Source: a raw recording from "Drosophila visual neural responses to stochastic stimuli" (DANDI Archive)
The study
The authors alter ion channel expression in single neuron types of the fly's motion-detection circuit and ask how the timing of excitatory and inhibitory inputs bears on the speed tuning of the direction-selective T4 and T5 cells. Mi1 is an excitatory medulla input to T4 (light edges).

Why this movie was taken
It is one of many recordings from control flies and flies with a channel manipulation, made to compare neural responses to visual stimuli. This living female Drosophila melanogaster expresses the bacterial sodium channel NaChBac in Mi1. One panel shows two-photon fluorescence (930 nm excitation) of Mi1 axons in the optic lobe with GCaMP6f, brighter when calcium rises. The clip is an excerpt (raw frames 2173-2952 of 11577), with 4 raw frames averaged per movie frame: 195 frames, 0 to 59.69 s, about 0.31 s apart, assuming the stated 13 Hz (the series header says 3 Hz, taken to be an error). Visual stimuli were used in the session, but what was shown during this clip, and when, is not stored. Frames appear already motion-corrected, so black margins or jumps may remain; horizontal stripes or uniform flicker are probably stray stimulus light. Smoothing is 1 px and contrast is fixed within this movie, not comparable between movies. Bleaching is uncorrected. Scale and orientation are unknown. The clip was not chosen for its content and may be uneventful.

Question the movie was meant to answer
Does calcium signal in the Mi1 axons change over this minute, and if so where, when and how fast?

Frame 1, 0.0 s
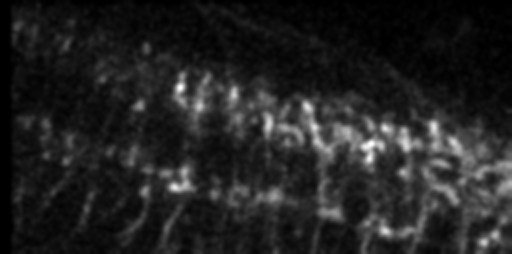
Mi1 neurons are columnar cells of the medulla, roughly one per point in visual space, and here their repeating processes form two bands of bright varicosities joined by thin neurites. Mi1 is known to arborize in layers M1, M5 and M9/10, contacting T4 dendrites in M10. Fine neurites continue beyond the thinner band, while outside the thicker one only a few faint fibres run obliquely past it, so these are probably M5 and M9/10, but the unknown orientation leaves that open.

From other work, L1 lamina cells release glutamate that inhibits Mi1 in the dark, with GABA also contributing [PMC6845231]. Light relieves this inhibition, and Mi1 depolarizes, lets calcium into its terminals and releases acetylcholine, giving T4 fast excitation. Mi1 is thought to signal largely through graded voltage. NaChBac, a slowly inactivating sodium channel, could amplify or prolong depolarization, shifting when excitation reaches T4 relative to its inhibitory inputs; in Kenyon cells, however, it lowers excitability instead [PMC12487611]. GCaMP6f reports the resulting calcium, blurred by indicator kinetics and frame averaging.

For now the arbors show uneven fluorescence, with a few strong varicosities in both bands and dim neurites between them. One frame cannot separate resting calcium from expression level, membrane density or focal depth, so this is a reference pattern and not evidence of activity.

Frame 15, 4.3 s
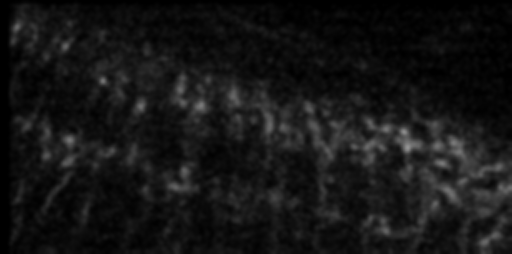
Most Mi1 arbors lose fluorescence abruptly after several seconds of little net change. The signal holds with modest flicker through 2.8 s, has slipped slightly in many columns by 3.7 s, then falls steeply by 4.3 s. The fall hits both varicosity bands and their connecting neurites together, as expected if whole Mi1 cells repolarize and calcium entry stops along the arbor. A drop within about 0.6 s is compatible with calcium clearance and GCaMP6f decay. If it is calcium, Mi1 probably lost its light-driven drive, for example through renewed L1 inhibition, and NaChBac was not locking these cells into a permanent plateau.

Columns at the far left do not follow: several varicosities there are as bright as at the start or brighter. This argues against uniform dimming or bleaching, and could mean different stimulation across visual space. However, a tissue tilt or focal shift could also do this, especially since several neurites and the faint fibre outside the thicker band fade too. Recovery in place would not by itself distinguish these.

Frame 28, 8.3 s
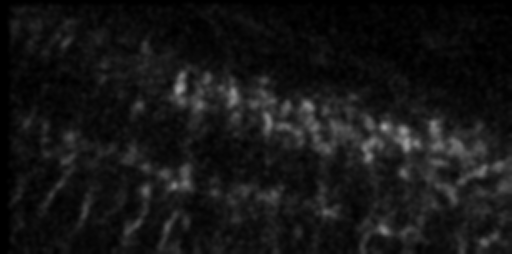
Mi1 arbors settle on a floor soon after the fall, then begin to recover together. Both varicosity bands and their neurites have lost about nine-tenths of their range by 5.2 s and drift only slightly lower until 7.7 s; by 8.3 s each band has regained about a third of it. The same varicosities brighten in place, as a calcium rise predicts. Probably light relieved L1 inhibition and the Mi1 cells depolarized together, with NaChBac perhaps boosting the rise. A quick loss, a flat floor and an abrupt return suit calcium that is cleared and then enters again, although the stimulus is unknown.

The far-left columns, earlier described as not following, did fade, about half a second later, and recover weakly so far. A neurite linking the bands disappears after 4.9 s, while oblique neurites beyond the thinner band stand out again at 8.3 s; they are probably Mi1 neurites regaining calcium with the rest. The far-left delay could reflect different stimulation across visual space or a brief tissue tilt.

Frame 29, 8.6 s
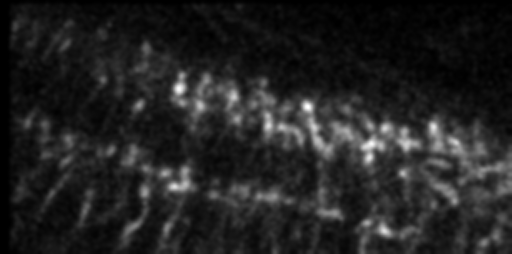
The Mi1 arbors continue the recovery that began by 8.3 s, and the signal is now strong in both layers. The thicker and thinner bands have each regained about four-fifths of their bright-phase range, up from about a third one frame ago. The thinner band only looked later because its fluorescence is weaker; relative to its own range it rose with the thicker one. In one central column a faint neurite can be followed between the two bands. This fits depolarization that involves whole Mi1 cells, with calcium entering along the arbor and no resolvable delay between layers, as expected since voltage should spread over this distance far faster than 0.3 s.

Several varicosities brighten in place while the tissue outside the thicker band stays dark, arguing against added stray light as the cause. Separate spots in the central column now join into one continuous process, which stronger signal alone could produce. NaChBac's share cannot be judged without a control.

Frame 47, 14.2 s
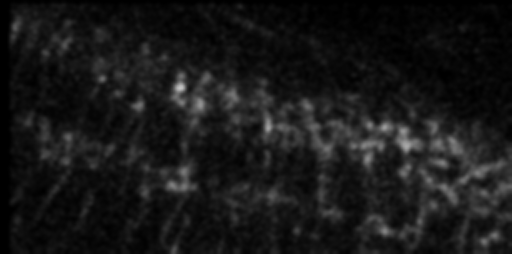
The Mi1 arbors hold the recovered signal for about five seconds, climbing a little until 11.7 s, then lose much of it within a second. Varicosities and neurites in both bands flicker but stay bright to 13.5 s, and the steep fall comes by 14.2 s. In the central columns the bent process in the thicker band, its neurite and its foot in the thinner band fade together but keep their outline, which favours falling calcium over a change of plane there. The tissue-free area beside the arbors also flickers more during this bright phase than during the preceding dim one, probably from stray stimulus light. Mi1 was therefore probably depolarized again and again by a fluctuating stimulus, faster than the averaging resolves, until that drive ended. NaChBac openings, which yield depolarizations lasting over 100 ms in other neurons [PMC12487611], are too brief for one to explain the plateau easily.

This second fall comes about ten seconds after the first, hinting at slow alternation, though two falls do not establish a rhythm. The far-left varicosities fade later than the rest, as in the first fall, while the oblique neurites dim with the arbors.

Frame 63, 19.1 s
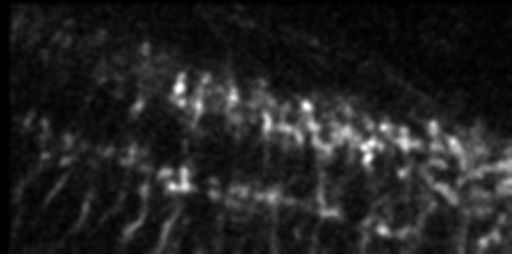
The Mi1 arbors complete a second cycle of falling and returning signal, which strengthens the idea of a slow alternation. Both bands lose most of what remained by about 15.1 s, then creep only slightly lower, to 17.5 s; they are a little brighter at 18.2 s and recover strongly by 19.1 s. The fall and the recovery each come about ten seconds after their counterparts in the first cycle. Such timing suggests a repeating stimulus that withdraws and then restores the drive to Mi1, though an intrinsic rhythm is not excluded. The loss follows a time constant of roughly 0.8 s, plausible for calcium clearance filtered by GCaMP6f, with only a small residue draining afterwards.

In the central columns the bent process, its neurite and its foot nearly vanish, then return with the same outline, favouring calcium entry along whole cells. The oblique neurites beyond the thinner band return with them. The thicker band's far-left varicosities have regained only about half of their range by 19.1 s, so those columns again lag, through weaker or later drive or a slight tilt of the tissue.

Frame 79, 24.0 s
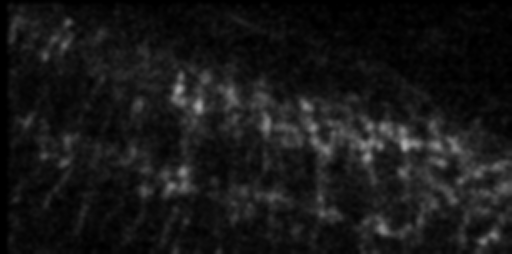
The Mi1 arbors hold their recovered calcium signal for about four seconds, then lose it in a third steep fall, about ten seconds after the second. Both bands stay near plateau through 22.8 s, ease slightly by 23.1 s and drop by 24.0 s. Three falls so evenly spaced make a slow periodic drive more likely, probably a stimulus that alternates between a fluctuating and a steady state, since stray light again flickers most while the arbors are bright. An intrinsic rhythm remains possible. NaChBac again fails to hold the cells depolarized. In the central columns the bent process, neurite and foot fade together in place, as expected if calcium entry stops along whole cells.

Meanwhile, far-left varicosities of the thicker band emerge from 22.5 s and persist as their neighbours darken, much as around the first fall. They could serve another part of visual space and follow a different time course, but a neurite below the thicker band also becomes clearer, so a small plane shift is also possible.

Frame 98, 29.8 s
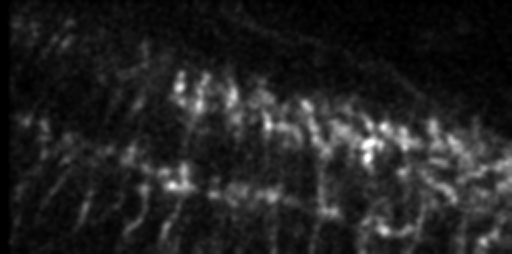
The Mi1 arbors complete a third cycle, but this return is the least abrupt so far. Calcium signal falls to about a tenth of its range by 24.6 s, stays near the floor through 27.7 s, begins to stir by 28.0 to 28.3 s and reaches about half by 28.6 s. It then slips at 28.9 s and climbs to about four-fifths only by 29.8 s. The onset is still about ten seconds after the previous one, which fits a periodic stimulus that lets many columns depolarize together. Weaker or interrupted early drive could explain the stagger.

Both bands and the bent process slip and climb together. At 28.9 s, however, the thicker band's far-left varicosities flare while the oblique neurites nearly vanish, and this reverses in the next frames, so a brief tissue movement probably contributes to the slip. Those far-left varicosities fell and rose with their neighbours over the whole cycle, which weakens the idea that they respond differently.

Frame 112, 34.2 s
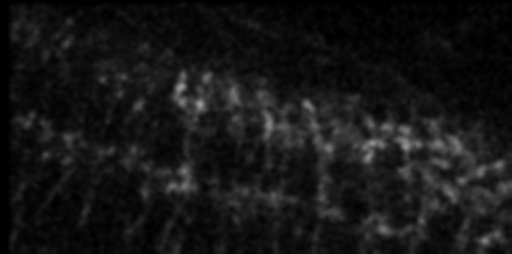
The Mi1 arbors lose their calcium signal in a fourth steep fall, again about ten seconds after the previous one, so the slow alternation now looks dependable. After a dip at 30.2 s they finish their staggered recovery by 30.8 s, then fluctuate strongly about a plateau, peaking at 33.2 s, before both bands darken by 34.2 s. The bright and dim phases each last roughly five seconds, which probably reflects a stimulus switching between two states, with Mi1 losing its drive at the fall. In other work, Mi1 calcium responses to 5 s light steps decay to a lower plateau within 2 s [PMC6845231]. Here no such decay appears; NaChBac could prolong depolarization, but a stimulus that keeps fluctuating would also keep driving the cells, and the background flicker favours that.

The bent process, its neurite and its foot dim together with their outline kept, as expected if calcium entry stops across the cell. Most far-left varicosities and oblique neurites fade too, which further weakens the opposite-phase idea. The fibre outside the thicker band also fades, so an optical contribution remains possible.

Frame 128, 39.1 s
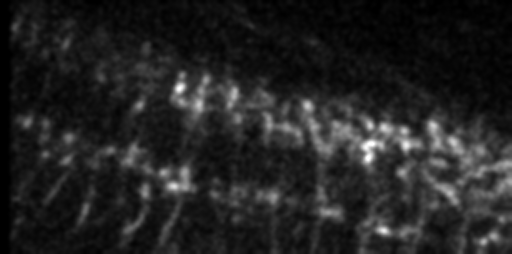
The Mi1 arbors complete a fourth cycle, and their calcium again returns abruptly. Most signal is lost by 35.1 s; then both bands fade shallowly, with one small flicker, to a low at 37.5 to 38.2 s, before recovering to about three-quarters of their range by 39.1 s, about ten seconds after the last return began. The loss is a quick fall with a small tail, perhaps calcium clearance or residual depolarization that NaChBac could support. Renewed drive probably depolarizes many columns together.

Both bands rise in step, each near two-fifths of its range at 38.5 s, so no delay between layers is resolved. The bent process, neurite and foot return in outline, favouring calcium entry along the cell, and the oblique neurites brighten with them. A neighbouring process gains a hooked outline and a neurite linking the bands has recovered less than the varicosities, so a slight plane difference may remain.

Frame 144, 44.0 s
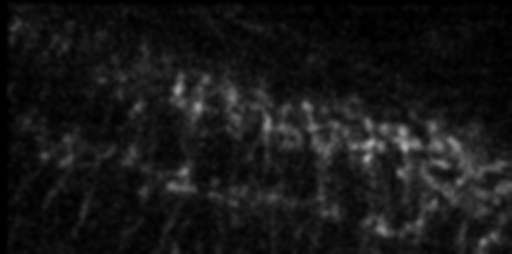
The Mi1 arbors lose their calcium signal in a fifth steep fall, again about ten seconds after the last, so the drive behind the alternation stays closely periodic. Calcium climbs a little further until 40.6 s. The central and right-hand columns then stay near plateau through 43.4 s before both bands darken by 44.0 s, probably as Mi1 loses its drive and calcium entry stops.

The plateau is less uniform than before: the bright varicosities in the left-hand columns sag from 42.2 s, by about a quarter, while the bent process stays bright. They are back at full brightness by 43.4 s, just before the fall, so this is a passing fluctuation in drive or focus and not early adaptation of those cells.

During the fall the lower end of the bent process turns into a faint loop and a neighbouring arch looks ring-like. A slight plane shift could do this, but so could uneven loss of signal from dim, overlapping neurites.

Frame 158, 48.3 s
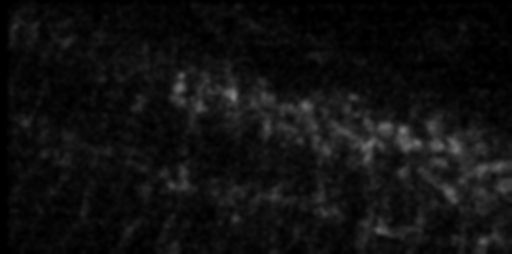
The Mi1 arbors finish their fifth fall and then sit near a floor, with the first modest return of calcium signal only at the end. Both bands keep darkening to 45.5 s, then stay dim with small fluctuations through 48.0 s. Calcium thus leaves within roughly two seconds, as expected if the cells stay repolarized while it is cleared. NaChBac evidently does not keep the terminals' calcium high in this phase.

By 48.3 s several thicker-band varicosities, especially in the right-hand columns, brighten in place. The thinner band looks weaker, but relative to its own range it has risen about as much, roughly a tenth. This is close to when the next return would be due, so it is probably the start of renewed calcium entry, but it barely exceeds the flicker. Processes below the thicker band also change in clarity during the dim phase, where weak signal makes outlines unreliable.

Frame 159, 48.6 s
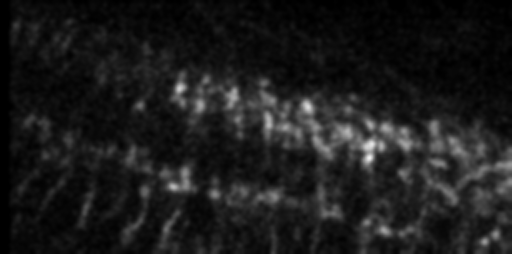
The Mi1 arbors make their fifth return, and about half of it falls within a single 0.3 s step, again about ten seconds after the last. Varicosities throughout the thicker band brighten sharply, the thinner band rises with them to a similar share of its range, and tissue outside the bands stays dark, arguing against stray light as the cause. This supports reading the weak rise at 48.3 s as the leading edge of calcium entry, probably as renewed visual drive depolarizes many columns at once. So fast a rise is within GCaMP6f's reach; NaChBac could steepen the depolarization, but only a control would show that.

The bent process, neurite and foot regain their earlier continuous form, as in previous bright phases. Just to their right a forked process resolves into two compact varicosities, and the oblique neurites beyond the thinner band return in proportion to the arbors. The recovered pattern matches earlier bright phases, so the jump is mainly calcium, with at most a small optical share.

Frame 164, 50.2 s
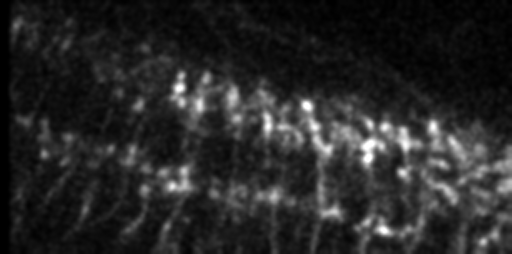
The Mi1 arbors keep gaining calcium signal for about 1.5 s after the abrupt return, so this recovery has a fast step followed by a slower climb, much like the extra rise up to 40.6 s in the previous cycle. In the central and right-hand columns the two compact varicosities, the bent process, its neurite and its foot brighten progressively with their outlines largely kept, as expected if calcium keeps entering along whole cells.

GCaMP6f alone would probably settle sooner, so calcium may be accumulating under sustained or repeated depolarization. Slowly inactivating NaChBac could support this, but repeated stimulation alone might do the same.

Not all of the climb need be calcium. A neurite joining a small varicosity to the thicker band becomes clearer, while the far-left oblique neurites level off after 48.9 s and the angled fibre at the far right loses definition, so a slight drift of the plane may add to it.

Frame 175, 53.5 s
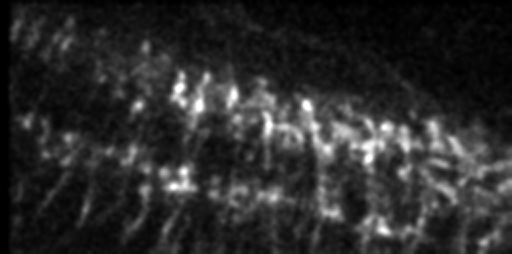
The Mi1 arbors step up to their brightest level so far, after a short dip, so the drive continues and even strengthens late in this phase. The bent process, its neurite and its foot dip slightly from 50.5 to 51.4 s. At 51.7 s both bands, their linking neurites and the oblique neurites rise together by about a fifth within one frame, and they hold that level through 53.5 s. The change is shared across the columns and outlines stay the same, which favours more calcium over a change of plane; stray light rises far too little to account for it.

A late step of this kind probably reflects stronger drive from the fluctuating stimulus, on top of the calcium already present. NaChBac could amplify it, but nothing here isolates its share.

The bright varicosities in the left-hand columns share the step and are strongest at 53.5 s. The bent process and its foot ease by less than a tenth in that last frame, which is within the plateau's flicker, although a sixth fall would soon be due.

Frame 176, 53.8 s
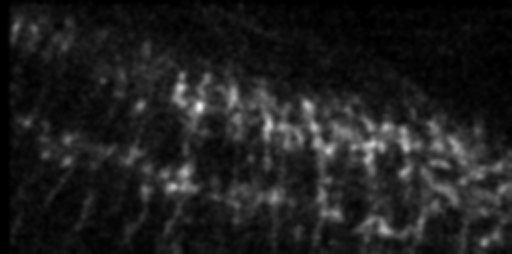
The Mi1 arbors enter their sixth fall, and both varicosity bands lose about a third of their brightness within a single 0.3 s step, about ten seconds after the fifth. The visual drive has probably ended, so the cells repolarize and calcium entry stops while clearance continues. The fall is still partial, since most varicosities stand well above their usual dim-phase level, as expected if calcium clearance and GCaMP6f decay take longer than one frame. NaChBac evidently does not hold the cells depolarized once the drive ends.

The bent process, its neurite and its foot dim together with their course largely kept, which again favours calcium loss along the whole cell. The drop follows directly from the brightest plateau of the clip, so a higher starting level does not delay the fall.

Small differences remain: a nearby neurite linking the bands nearly disappears and its separate lower varicosities merge into an arch, while some far-left varicosities stay clear. A slight plane shift could add to these.

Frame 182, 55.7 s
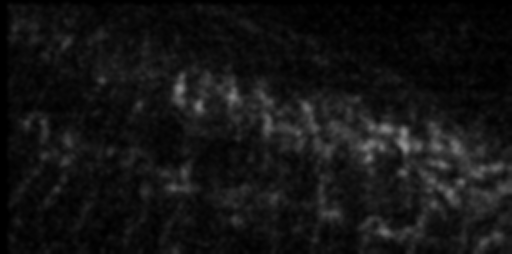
The Mi1 arbors complete most of their sixth fall. Both varicosity bands dim frame by frame until about 54.8 s, then change little. With the step at 53.8 s, most of the loss takes a little over a second and slows as it proceeds, as expected if calcium entry has stopped and clearance, filtered by GCaMP6f decay, is removing what remains. L1 inhibition probably holds the cells repolarized. NaChBac sustains no obvious plateau, though without a control a modestly slowed decay would go unnoticed.

The bent process, its neurite and its foot fade together with their course preserved, supporting calcium loss along the whole cell. The thicker band keeps more signal than the thinner one, especially in the right-hand columns, which could be higher resting calcium or simply more indicator.

By 55.7 s a curved far-left process sharpens and a few thicker-band varicosities look slightly brighter while their neighbours stay dim, probably a small plane shift and not renewed calcium entry.

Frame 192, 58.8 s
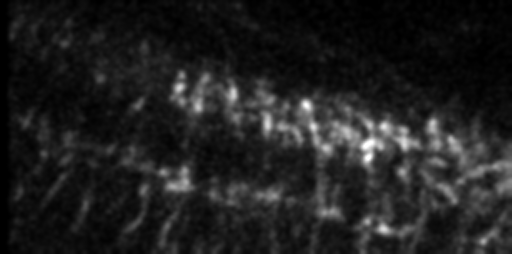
The Mi1 arbors make their sixth return, again about ten seconds after the last, so the calcium signal has followed a closely periodic drive throughout this clip. First the signal that had lingered since 54.8 s drops once more, by 56.0 s, in both bands. They then stay on a floor with small fluctuations, lowest at 56.9 s, until 57.8 s. Lingering residual depolarization or calcium clearance could explain the delayed last step. The right-hand columns stir slightly by 58.2 s, then both bands and their linking neurites brighten steeply by 58.8 s, probably as renewed visual drive depolarizes whole cells together. The foot rises with the bent process, so no lag between layers is resolved.

The recovered pattern resembles the previous return, including a stubby process resolving into two compact varicosities, and the oblique neurites brighten in proportion to the arbors. The far-left columns have recovered less than the others so far. NaChBac's share remains unknown without controls.

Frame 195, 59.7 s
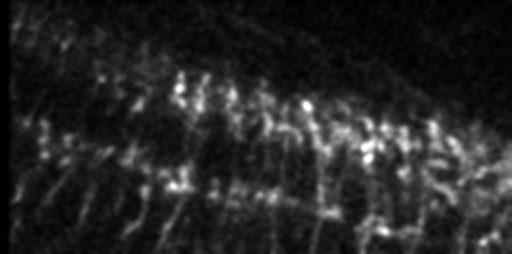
The Mi1 arbors stay in the sixth bright phase, so their drive probably continues. Both bands slip slightly through 59.1 and 59.4 s, then rise beyond their earlier level by 59.7 s. A dip this brief resembles the flicker of earlier plateaus and is not a new fall. The final gain is about a quarter in the bent process and its neurite and larger at far left, where varicosities of both bands brighten by half or more. Such a shared step resembles the late climb after earlier returns, but one frame cannot establish that.

Stray light rises a little in the same frame, far too little to explain the gain. The outlines of the central arbors do not change, so most of it is probably calcium; the far-left varicosities may also have moved slightly into the plane.

Over the minute, Mi1 calcium probably fell and returned six times, roughly every ten seconds, without obvious rundown. NaChBac did not lock the cells depolarized, but its effect on timing needs controls.

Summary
Mi1 neurons relay light increments to T4. From other work, L1 inhibits Mi1 in the dark, with GABA contributing [PMC6845231]; light lifts this inhibition, Mi1 depolarizes, calcium enters its terminals and acetylcholine is released. Here GCaMP6f signal in two bands of Mi1 varicosities, probably M9/10 and M5, alternated between bright and dim phases of roughly five seconds, with a three- to fivefold change. Falls passed halfway at about 4.0, 13.9, 23.8, 34.0, 43.7 and 54.0 s, and returns at about 8.4, 18.7, 29.3, 38.5, 48.5 and 58.5 s. Both bands and their linking neurites changed together, with no resolvable lag, as expected if whole cells depolarize and repolarize in many columns at once. Background light outside the tissue flickered more in every full bright phase, so the drive was probably a fluctuating stimulus alternating with a steady one, though its content is not stored. NaChBac did not lock the cells depolarized; whether it changed their timing cannot be judged without a usable control. The arbors were as bright late as early, and brightest at 51.7 to 53.5 s, so there was no rundown.

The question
Yes, with limits. Mi1 calcium very probably fell and returned six times at intervals of about ten seconds, across both bands. On average the loss fell below a tenth within about 1.5 s of half-fall, with a time constant near 0.7 s. Returns regained about four-fifths within 0.6 s and the rest over about two seconds. The return of 48.3 to 48.6 s gained about half in one 0.3 s step; the third was staggered, slipping at 28.9 s. Far-left columns changed less, and lagged the first three falls by 0.3 to 0.7 s. Bright and dim arbors kept largely the same pattern, and oblique neurites rose and fell in proportion, so calcium explains most of the change. Brief plane shifts, as at 28.9 s, still limit far-left amplitudes. All times depend on the assumed 13 Hz, and frame averaging hides faster events.

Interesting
Signal stayed high through each bright phase without decay, while in other work Mi1 calcium responses to 5 s light steps decay to a plateau within 2 s [PMC6845231]. A fly overexpressing slowpoke, without NaChBac, shows a similar ten-second alternation and sustained phase in this dataset, so a fluctuating stimulus probably maintains it and NaChBac is not required. I am fairly sure of the plateau, less sure of its source; steady and fluctuating light in both genotypes would separate these.

Calcium returned abruptly, and left with a fast decay and small tail. The decay looks alike in the slowpoke fly, so it probably reflects calcium clearance and GCaMP6f more than NaChBac. The rise looks slower there, but single flies of unknown timing cannot assign this to a channel. Voltage imaging with logged stimuli in matched controls would test it.

The drive seemed to strengthen within the sixth bright phase, when all columns stepped up by about a fifth at 51.7 s. Whether stimulus history or a change of state in the fly caused this is unknown. A stimulus log, a behaviour camera and a calcium-insensitive red marker in Mi1 would tell these from movement.

